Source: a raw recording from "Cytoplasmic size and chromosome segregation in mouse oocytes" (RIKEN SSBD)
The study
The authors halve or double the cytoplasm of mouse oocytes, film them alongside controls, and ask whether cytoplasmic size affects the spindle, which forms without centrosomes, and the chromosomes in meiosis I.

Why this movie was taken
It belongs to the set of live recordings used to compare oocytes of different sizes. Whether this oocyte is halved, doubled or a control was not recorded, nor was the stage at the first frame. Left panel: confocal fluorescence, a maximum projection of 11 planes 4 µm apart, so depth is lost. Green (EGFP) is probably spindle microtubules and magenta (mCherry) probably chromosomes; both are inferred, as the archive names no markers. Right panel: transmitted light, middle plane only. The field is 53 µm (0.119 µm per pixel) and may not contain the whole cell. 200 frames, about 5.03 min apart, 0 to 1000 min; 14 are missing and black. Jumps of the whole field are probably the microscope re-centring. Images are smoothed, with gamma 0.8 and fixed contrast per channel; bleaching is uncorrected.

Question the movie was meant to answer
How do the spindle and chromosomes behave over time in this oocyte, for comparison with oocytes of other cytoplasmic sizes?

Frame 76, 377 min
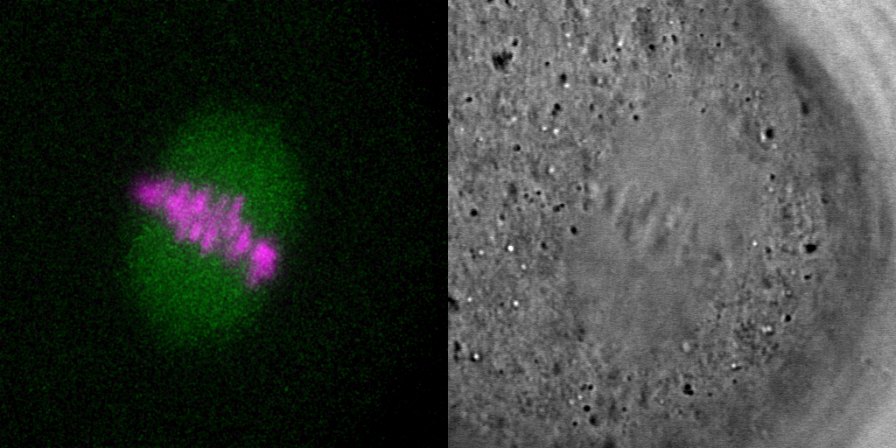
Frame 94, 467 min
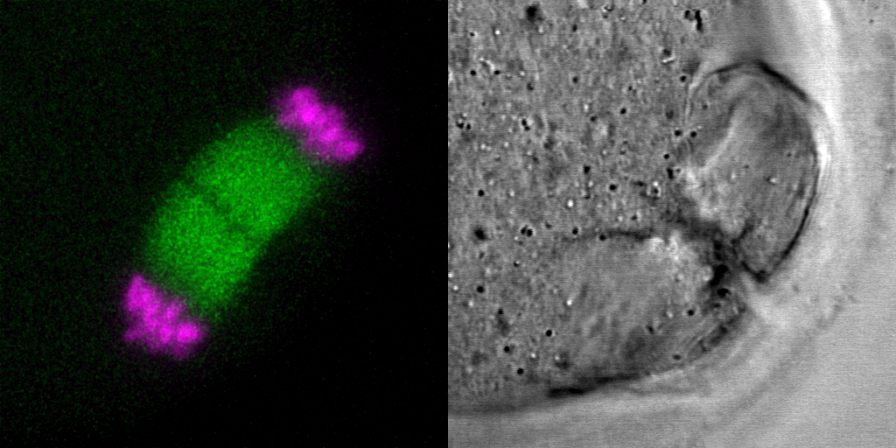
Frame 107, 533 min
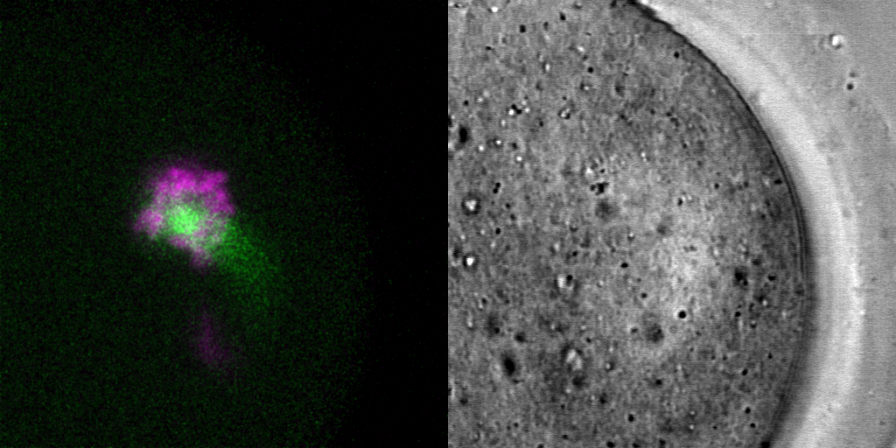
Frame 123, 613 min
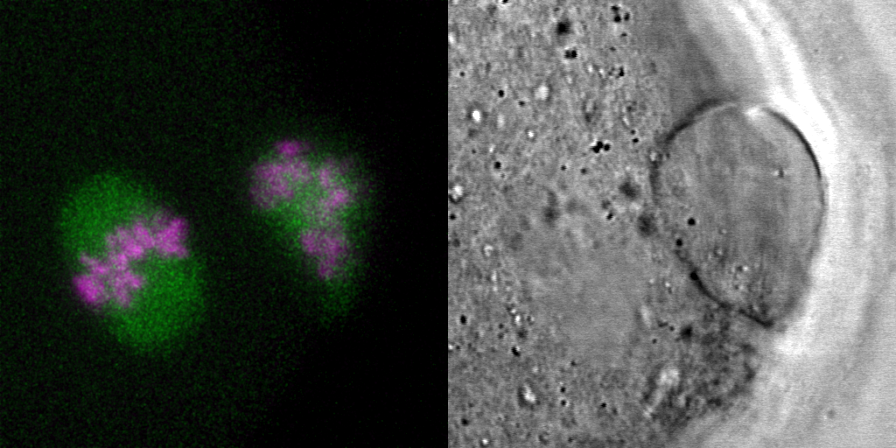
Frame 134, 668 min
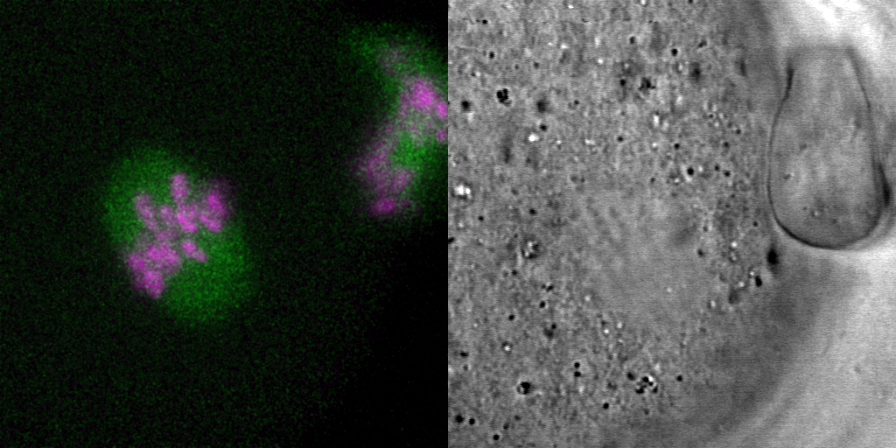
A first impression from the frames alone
A nearly symmetric two-lobed division is converted into an unequal one. At 467 min each chromosome set lies in its own lobe on either side of the furrow, with the spindle nearly parallel to the surface. By 482 min one lobe is a distinct clear sac and granular cytoplasm has largely refilled the other, so asymmetry is decided after cleavage began. Other work describes rescue of asymmetry after anaphase onset (PMC6168559). What selects the winning lobe is not explained here. Small differences in cortical tension or in each set's distance to the cortex are possible (inference).

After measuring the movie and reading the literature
Egg starts two bulges, keeps one polar body
In both of the two mouse eggs that divided on film, the division apparatus lay nearly along the cell surface, the membrane bulged beside both chromosome sets, and within about 20 to 30 minutes one bulge was reabsorbed while the other became the polar body; closely related behaviour is already in print.

An oocyte must divide very unequally. That is easy when the spindle stands upright against the surface, since only one chromosome set is near the membrane. In this oocyte the spindle lay almost along the surface in projection, 2° at anaphase. Between 452 and 457 min the plate split and a deep furrow appeared on the surface side, with a clear bulge beside each set. Two bulges coexisted until 472 min. Then set A sank from 7 to 18 µm from the visible membrane while set B stayed within about 3 µm, and by 482-487 min only B's bulge remained. Later frames show one polar body beside an oocyte with a new spindle.

The first reader was right that two bulges form and that one is lost after furrowing began. 'Nearly symmetric' fails for this cell: in the one transmitted-light plane B's bulge had 2-3 times A's area from the first furrow. These are hand traces, not volumes, and chromosomes are projected, so which lobe a set occupies is uncertain in depth. Projection cannot itself make the bulges, which are seen in an unprojected plane.

The sister oocyte L10 (8-11°) shows it better: two bulges of similar size at 432-452 min, the later loser larger at 452-457 min, and gone by 462 min. That makes 2 of 2 dividing oocytes. The other two movies never divide, so they do not test the link to spindle angle; I had no oocyte dividing with an upright spindle.

What picks the winner is unresolved. In L10 the extruded set was nearer the membrane beforehand. In the main oocyte it was not: the retained side was nearer at 437-447 min, and B was clearly nearer only from 462 min, when the outcome may already have been under way.

The explanation exists in print. In meiosis II two protrusions form, the state becomes unstable as the furrow ingresses and one collapses; the cluster nearer the cortex tends to be extruded (PMC8448345). In meiosis I, non-perpendicular spindles furrow early on the near side and still divide unequally if one pole anchors and protrudes (PMC6168559). What is left as new is the paired-bulge sequence in meiosis I, in two oocytes of unknown treatment. I did not see that paper's movie, and could read only the abstract of the source paper. Mechanism is inference, since no actin or myosin was imaged. A useful next step is to score spindle angle, both set-to-cortex distances and the winner in every dividing oocyte of the archive, from the original stacks.

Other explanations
1. Asymmetry was already fixed at the furrow and the second bulge was a passive fold lifted by the elongating spindle. FOR: in the main movie B is 2-3 times A from 457 min. AGAINST: in L10 the losing bulge is similar to or larger than the winner and is a round, clear-walled lobe. About 35% for the main oocyte, 10% for both; it overlaps with the best explanation.
2. Imaging: the cell rolls, a second bulge leaves the TL plane, or projection puts a set beside a bulge that it is not in. FOR: field jumps, overlap at 518-533 min, one TL plane; in L10 some overlays show a set straddling a lobe boundary. AGAINST: bulges are seen in the TL plane, which is not projected; set A moves from 7 to 18 µm from the membrane; one polar body is seen later; L10 repeats it. Set membership of a lobe and bulge ratios could be distorted. About 8% that it produced the loss of a bulge.
3. Altered cytoplasmic size or handling. FOR: treatment unrecorded. AGAINST: each has one germinal vesicle or spindle, and full-arc circle fits give about 57-68 µm (main) and 68-79 µm (L10), rough from part of the edge. Not excluded; about 15% that it contributes.
4. A difference in cortical tension picks the winner: not testable here.

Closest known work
Nearest: PMC6168559 (opened), mouse meiosis I, untreated oocytes. Non-perpendicular spindles at the cortex furrow early on the near side; if one pole anchors to the cortex, migration and protrusion give an unequal division (n = 13, Fig. 8f), otherwise near-symmetrical cleavage. Same: division, geometry, early one-sided furrow, asymmetry decided after anaphase onset. Differs: the text describes one pole protruding, not two bulges with one lost; its figure and movie were not seen. It mentions paired protrusions for meiosis II.
PMC8448345 (opened): meiosis II. Two protrusions over the DNA clusters, one collapses as the spindle rotates; the extruded cluster tended to be nearer the cortex beforehand (76.4% in experiments); called stochastic symmetry breaking. Same: sequence. Differs: meiosis II, where the spindle is normally parallel, with 3D tracking.
PMC3690527 (opened): two Cdc42-rich protrusions in anaphase II, one remains; a single cap is described in meiosis I, and the first polar body can form without functional Cdc42, which weakens a direct transfer of the meiosis II mechanism.
PMC3179692 (opened): cap protrusion and one-sided, distance-dependent furrow in activated MII eggs.
PMC7341875 (opened; searched terms gave no match, abstract only): slow midzones in Nampt-depleted oocytes furrow deep before protrusion.
Left as new: the paired-bulge sequence described in meiosis I, in 2 oocytes.

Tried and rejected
Counting dark granules in 5 µm discs: swamped by membrane edges, not used. Texture ratio: rises at both sets in the main movie, not specific. Circle fits to the cell edge: poor once the polar body forms, and 54-80 µm in L27, so size class not assigned. Bulge size as predictor: fits the main movie, fails in L10 at 452-457 min. 'Nearer set wins': holds throughout in L10, fails in the main movie before 462 min. Could not be run: volumes, tilt in depth, actomyosin, an upright-spindle comparison. Searches for paired bulges in meiosis I found none beyond the papers listed.

